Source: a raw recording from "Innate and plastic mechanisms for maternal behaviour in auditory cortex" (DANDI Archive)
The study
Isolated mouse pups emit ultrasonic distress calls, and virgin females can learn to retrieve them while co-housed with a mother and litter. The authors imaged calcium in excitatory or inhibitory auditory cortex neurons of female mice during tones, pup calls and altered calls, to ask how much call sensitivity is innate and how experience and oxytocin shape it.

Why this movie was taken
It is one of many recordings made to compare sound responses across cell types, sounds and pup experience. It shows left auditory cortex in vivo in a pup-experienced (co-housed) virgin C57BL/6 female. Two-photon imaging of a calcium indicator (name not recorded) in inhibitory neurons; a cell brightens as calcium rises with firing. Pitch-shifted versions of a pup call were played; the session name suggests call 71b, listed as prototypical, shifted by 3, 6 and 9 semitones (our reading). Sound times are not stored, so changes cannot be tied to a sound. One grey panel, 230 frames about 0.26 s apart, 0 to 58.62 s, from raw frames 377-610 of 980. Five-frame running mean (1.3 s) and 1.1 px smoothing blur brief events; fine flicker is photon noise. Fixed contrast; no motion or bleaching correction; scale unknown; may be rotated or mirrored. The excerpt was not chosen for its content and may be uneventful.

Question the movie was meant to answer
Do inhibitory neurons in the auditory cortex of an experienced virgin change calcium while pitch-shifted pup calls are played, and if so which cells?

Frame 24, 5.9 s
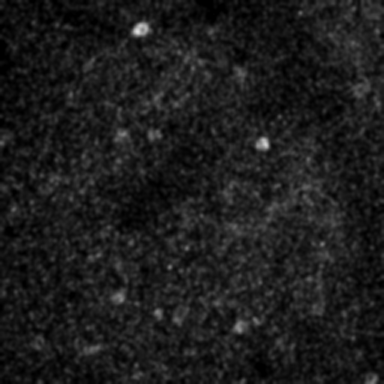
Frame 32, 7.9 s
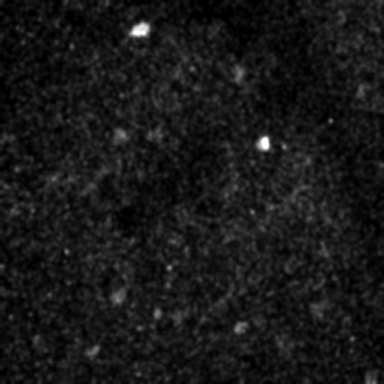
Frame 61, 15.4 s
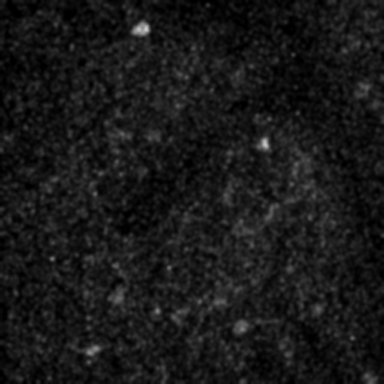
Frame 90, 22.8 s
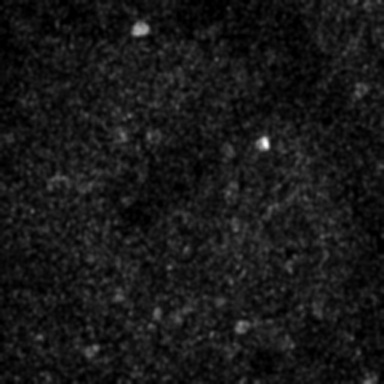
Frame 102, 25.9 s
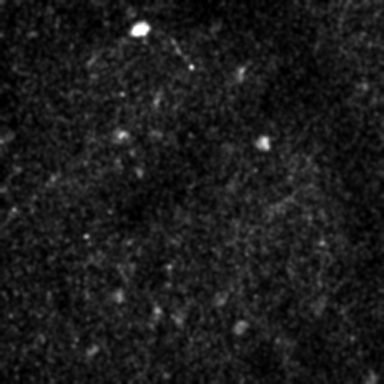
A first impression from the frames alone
The six neuropil response sizes repeat as high-low-high, as if three sounds were played in fixed rotation. The measured peaks above rest are about 42, 19, 42, then 35, 16, 32%. The second triplet repeats the first at about three quarters to five sixths of its size. A fixed order of three pitch shifts would give this pattern, with one shift driving inhibitory neurites weakly and mild adaptation or bleaching between cycles. This goes beyond treating the weak events as trial variation. If two of six events are low at random, they fall three apart about one time in five, so the evidence is suggestive only.

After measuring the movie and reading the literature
Uneven brain responses to calls; rotation unproven
Every ten seconds a glow spreads through the fine nerve fibres of this mouse's hearing cortex, and two of the six glows, three apart, are weak, but six events cannot show that three sounds were played in a fixed rotation.

First, what could not be tested: the excerpt holds 6 of about 24 inferred sound slots and no stimulus file, so a three-sound rotation cannot be settled here.

The mesh of fine inhibitory processes brightens at regular times. On raw frame numbers the six slots are 400, 440, 480, 520, 560 and 600, exactly 40 frames (10.24 s) apart, and each is followed by a neuropil maximum. The same grid holds in four of five other movies, from EV40, EV31, this mouse and naive NV33; NV33's tempo-morph movie does not lock. Sounds are therefore very probably the trigger, by inference. That timing is the solid part.

The sizes are roughly as reported: right-mid peaks of 38.5, 17.5, 43.0, 28.7, 12.5 and 31.4% over baseline with cell bodies masked. Events two and five are weakest in every right-mid window and in five of six regions. Lateral motion here is about 0.2 px and unrelated to brightness.

The claimed repeat is weaker. Rank order in the two triplets agrees in only 22% of windows, and by whole-field rise the fourth event is largest. The fifth follows an unscheduled event by about two seconds, and its rise of 2-4% is below one off-schedule SD. Seven of eight permutation tests give p of 0.10 to 0.20; one, with the reader's region and measure, gives 0.022. Two weak events fall three apart one time in five by chance. The weakest two are three apart in one of three pitch-shift movies, this one, though order could differ and the other two movies move more.

If three sounds rotated, events three apart might share a spatial shape. Neuropil shape was no more alike at three apart (rank p 0.33-0.73), whereas simulated sound-specific patterns at 0.3 of the mean response ranked first in 83% of runs. Cell bodies showed no triplet repeat (median r -0.18 over 37 regions). Neither test sees sounds that differ only in overall drive, and raw map distance leans towards the three-apart pairing (p 0.07-0.13).

Rotation stays possible at 15-20%: about 24 slots would hold eight cycles of three, and the file name lists three shifts. The running mean cannot make a three-event cycle; a six-event excerpt can.

My reading is sound-evoked inhibitory neuropil responses of varying size, cause and order untested, in one mouse. Nearest known are coherent neuropil trial fluctuations in visual cortex (PMC5519560) and trial variability in auditory cortex (PMC12685297); only the instance is new. The source paper could not be opened.

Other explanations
1. Fixed rotation of three pitch shifts, second weak (reader's view): about 15-20%. For: both weak events are at position 2 of 3; 24 inferred slots fit 8 cycles; three shifts named. Against: 7 of 8 tests not significant, 0 of 2 other pitch-shift movies, no sound-specific spatial shape (lag-3 rank p=0.33-0.73 at 4-12 tiles per side). In simulation at 6x6 tiles, random sound-specific patterns at 0.3 of mean-map strength ranked first in 83% of runs in this movie (5% with none; 66% in EV40, 98% in EV31). The test is blind to sounds that change only overall gain.
2. Shuffled playback with one weakly effective sound: fits, and is not separable from pure trial variation.
3. Four-sound cycle (6 repeats also fill 24 slots): slots 10 and 14 would be the same sound but give 18.4 and 2.3%; disfavoured, not excluded.
4. Preceding activity suppresses or occludes the response: plausible for slot 14 and EV31 slot 12 (6.6%), not slot 11. The pooled pre/response rho of -0.63 is uninformative, since the same subtraction gives -0.92 off schedule here.
5. Movement: lateral shift negligible in this movie. In EV40 shift correlates with neuropil at 0.71 and EV31 shifts reach 3-5 px, which weakens those comparisons. Axial motion and sound-triggered arousal are untested.
6. Bleaching or adaptation between triplets: mixed. Right-mid events 4 and 6 are smaller than 1 and 3; whole-field event 4 is the largest. Not established.

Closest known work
Nearest opened: PMC5519560, two-photon neuropil in mouse V1: stimulus-driven, with trial fluctuations coherent over at least 200 um and dependent on brain state. Same: broad evoked neuropil signal with spatially shared trial variation. Differs: visual cortex, OGB/GCaMP6s, not restricted to inhibitory cells. It finds neuropil more reliable than cells, which mildly favours a stimulus cause for large size differences.
PMC12685297 (opened): auditory cortex, high trial-by-trial variability to the same sound; neuronal ensembles, not neuropil or pup calls.
PMC13321355 (opened): pup-call c-Fos mapping; cites the source study; no single-trial imaging.
PMC8387235 (opened): co-housed virgins, photometry and pup calls; passages read give no order for this recording.
PMC9905016, PMC13326863 (abstracts only): sound-evoked movements and cortical activity.
Left as new: only the instance, unequal field-wide responses of inhibitory-cell neuropil during pitch-shifted pup calls in one mouse.

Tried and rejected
Could not run: the three-event cycle over all slots and comparison with the stimulus file. Tried: region and window change (two lowest stable, rank order not); exact permutation; spatial matching at 1-4 px smoothing (rank p=0.60-0.73); coarse tiles after removing the mean map, with simulated control; per-soma triplet correlation; four-sound cycle; xy motion. A shared top-right/top-mid ratio in events 1 and 4 was noticed in a check and failed the tile test (residual r -0.37 to -0.13). Pre-event level versus response was rejected as mathematically coupled.
Processing: a 5-frame running mean cannot create a 40-frame period or a three-event cycle, but it blurs event 5 with the event before it and lowers peaks. The excerpt can create the apparent cycle: 6 of about 24 events is short enough for chance.

